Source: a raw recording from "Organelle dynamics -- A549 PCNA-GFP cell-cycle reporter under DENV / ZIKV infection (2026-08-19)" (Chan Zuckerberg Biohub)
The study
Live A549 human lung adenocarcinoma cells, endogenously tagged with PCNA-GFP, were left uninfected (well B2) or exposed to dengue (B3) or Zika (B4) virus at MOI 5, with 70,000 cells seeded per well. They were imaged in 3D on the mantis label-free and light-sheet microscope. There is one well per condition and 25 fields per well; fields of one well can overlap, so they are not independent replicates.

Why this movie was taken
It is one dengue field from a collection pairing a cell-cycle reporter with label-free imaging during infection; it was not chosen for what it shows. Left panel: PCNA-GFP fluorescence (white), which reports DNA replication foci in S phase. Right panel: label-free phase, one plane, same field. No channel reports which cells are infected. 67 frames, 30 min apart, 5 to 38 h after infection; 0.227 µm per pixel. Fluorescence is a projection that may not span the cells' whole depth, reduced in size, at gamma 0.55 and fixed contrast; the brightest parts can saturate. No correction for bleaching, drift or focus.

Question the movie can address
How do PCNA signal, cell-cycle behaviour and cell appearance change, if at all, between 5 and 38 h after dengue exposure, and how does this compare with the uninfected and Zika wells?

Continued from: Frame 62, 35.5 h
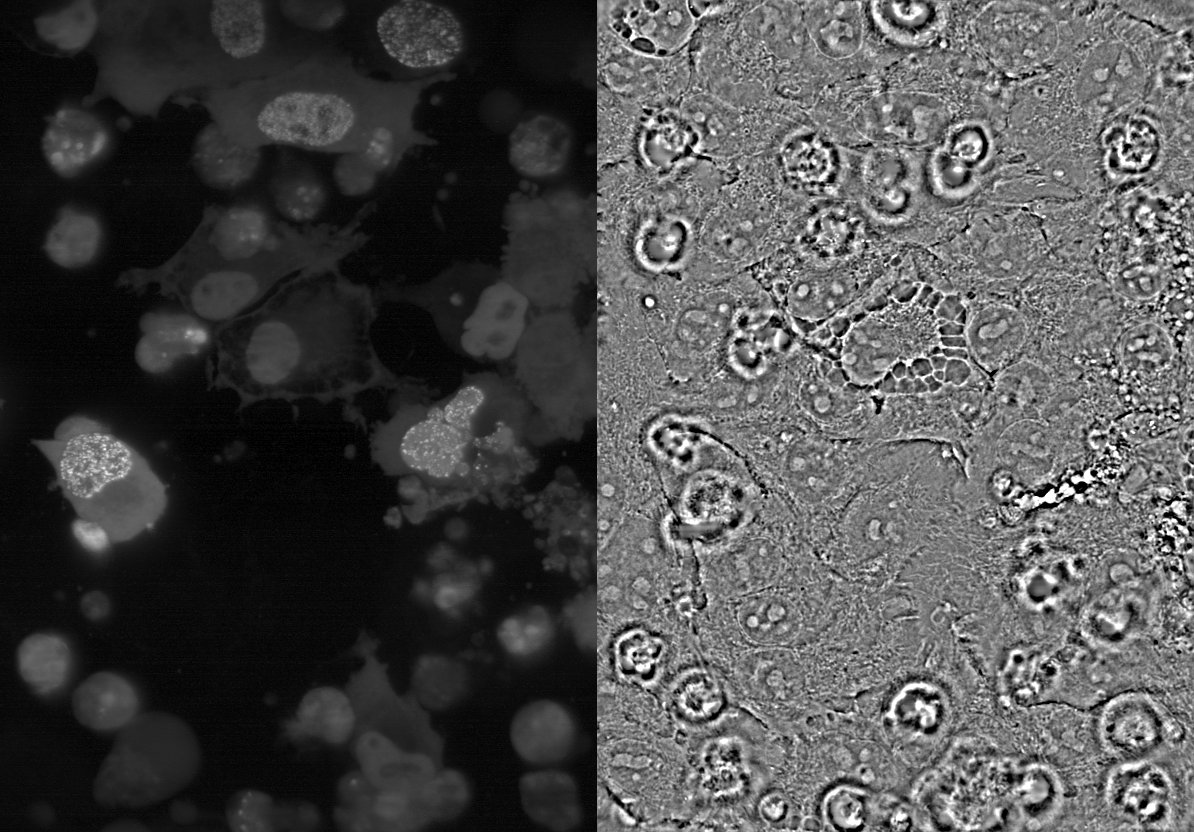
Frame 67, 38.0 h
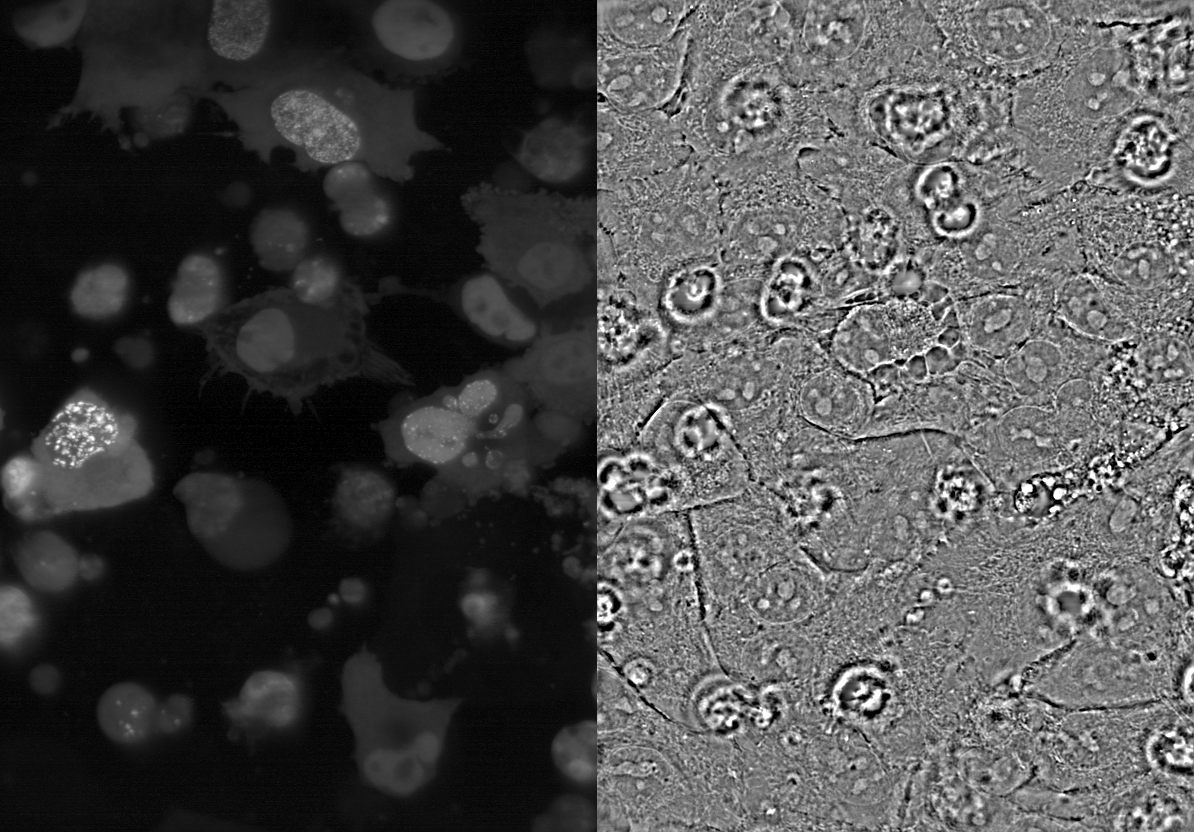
The surviving cells still complete replication at 38 h. The upper-right nucleus gathers PCNA into sparse clusters by 36.5–37.0 h and is smooth by 37.5 h, as clamps unload at the end of S phase. The central nucleus and its side bodies lose nearly all their foci together by 37.0 h, suggesting they share one replication programme. The left cell progresses to large late-S clusters despite its bright cytoplasm, so the earlier stress did not stop synthesis. The two uppermost nuclei remain in S phase after at least 6 h.

Vacuolation does not predict imminent death here. The less affected partner collapses into blebbed bodies by 36.5 h, while the heavily vacuolated cell keeps its nucleus and shows fewer vacuoles by 38.0 h. A detached-looking cell carries a balloon of PCNA-filled cytoplasm, probably swelling late in death.

This field shows no uniform cell-cycle block, but cells die throughout its later hours. Whether dengue contributes requires comparison with the uninfected and Zika wells and an infection marker.

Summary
PCNA clamps DNA polymerases to their template, so its pattern follows the cell cycle. Foci appear as S phase begins, coarsen through late S, and vanish within 30–60 min as synthesis ends. PCNA then stays smooth through G2 and fills the cell when the nuclear envelope breaks down.

From 5 to 17 h the cells cycled asynchronously, and several went from the end of S phase to mitosis in about 1–1.5 h. Some divisions blebbed heavily yet recovered, one cell probably died at 10 h, and one mitosis lasted about 4 h with an unclear outcome. From about 15–18.5 h, cells began collapsing directly from interphase into vesicular bodies, probably by apoptosis, with at least five collapses between 25.5 and 27.5 h. From about 30.5 h some still-spread cells filled with clear vacuoles. Survivors still divided at about 23, 25 and 33.5 h; the two daughters of the 23 h division both entered S phase at 32 h, after about 9 h in G1. Other nuclei finished S phase at 37–37.5 h. By 38 h, rounded remnants were scattered among many flat cells, most with little PCNA signal.

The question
Largely answered for appearance, partly for the cell cycle, not for cause. This field shows no uniform block: S-phase patterns persist to 38 h and mitoses to 33–33.5 h. The main change is loss of PCNA-positive cells by collapse.

Three uninfected fields also keep replicating and show only isolated blebbed bodies, with no build-up to 38 h. A second dengue field repeats the accumulating remains and the clear vacuoles. One Zika field is intermediate, with some remains and many S-phase nuclei at 38 h. Strongly textured phase area, which includes dividing cells and edges, rises from 4–6% before 14 h to about 23% at 27.5–34.5 h here and from at most 3% to 12–14% in the second dengue field. It goes from 3–5% to 11% with Zika and is 3% or less in the controls at every time sampled.

If light exposure was equal, phototoxicity alone is a poor explanation, and crowding alone is unlikely because the Zika field is at least as dense. Dengue can kill A549 cells in other work, with about 16% sub-G1 cells at MOI 5 (PMC3817122). The controls are sparser and have weaker phase contrast, however, each condition is one well and no infection marker exists, so dengue as the cause is supported rather than proven.

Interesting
1. PCNA-bright cells seem to die preferentially: nearly all rounded or vesicular remains carry PCNA, while many cells with little signal stay flat. Bright cells in the uninfected fields survive, so tag or light stress alone does not explain it; it might add to infection. Confidence is moderate for the pattern, since rounding concentrates signal, and low for the cause. Score deaths against initial PCNA intensity in all wells, with an infection stain and a reduced light dose.

2. G2 may lengthen, from about 1–1.5 h early to 2.5–3 h near 24 h and 4.5 h near 33 h. An uninfected cell, however, stayed smooth and undivided for at least 8 h after S phase, so long G2s are not specific to dengue. Confidence is low: few cells. Track many cells across wells, stain γH2AX, and test ATR or CHK1 inhibition.

3. Nuclear bodies sharing one cytoplasm replicate together. All bodies of an upper-left multinucleate cell gained foci by 22 h, and the bodies beside the central nucleus lost theirs with it by 37 h. They may be separate nuclei, micronuclei or connected lobes. Confidence is moderate for the timing and low for the structure. Use lamin and DNA labels with an EdU pulse, and examine the 3D stacks.

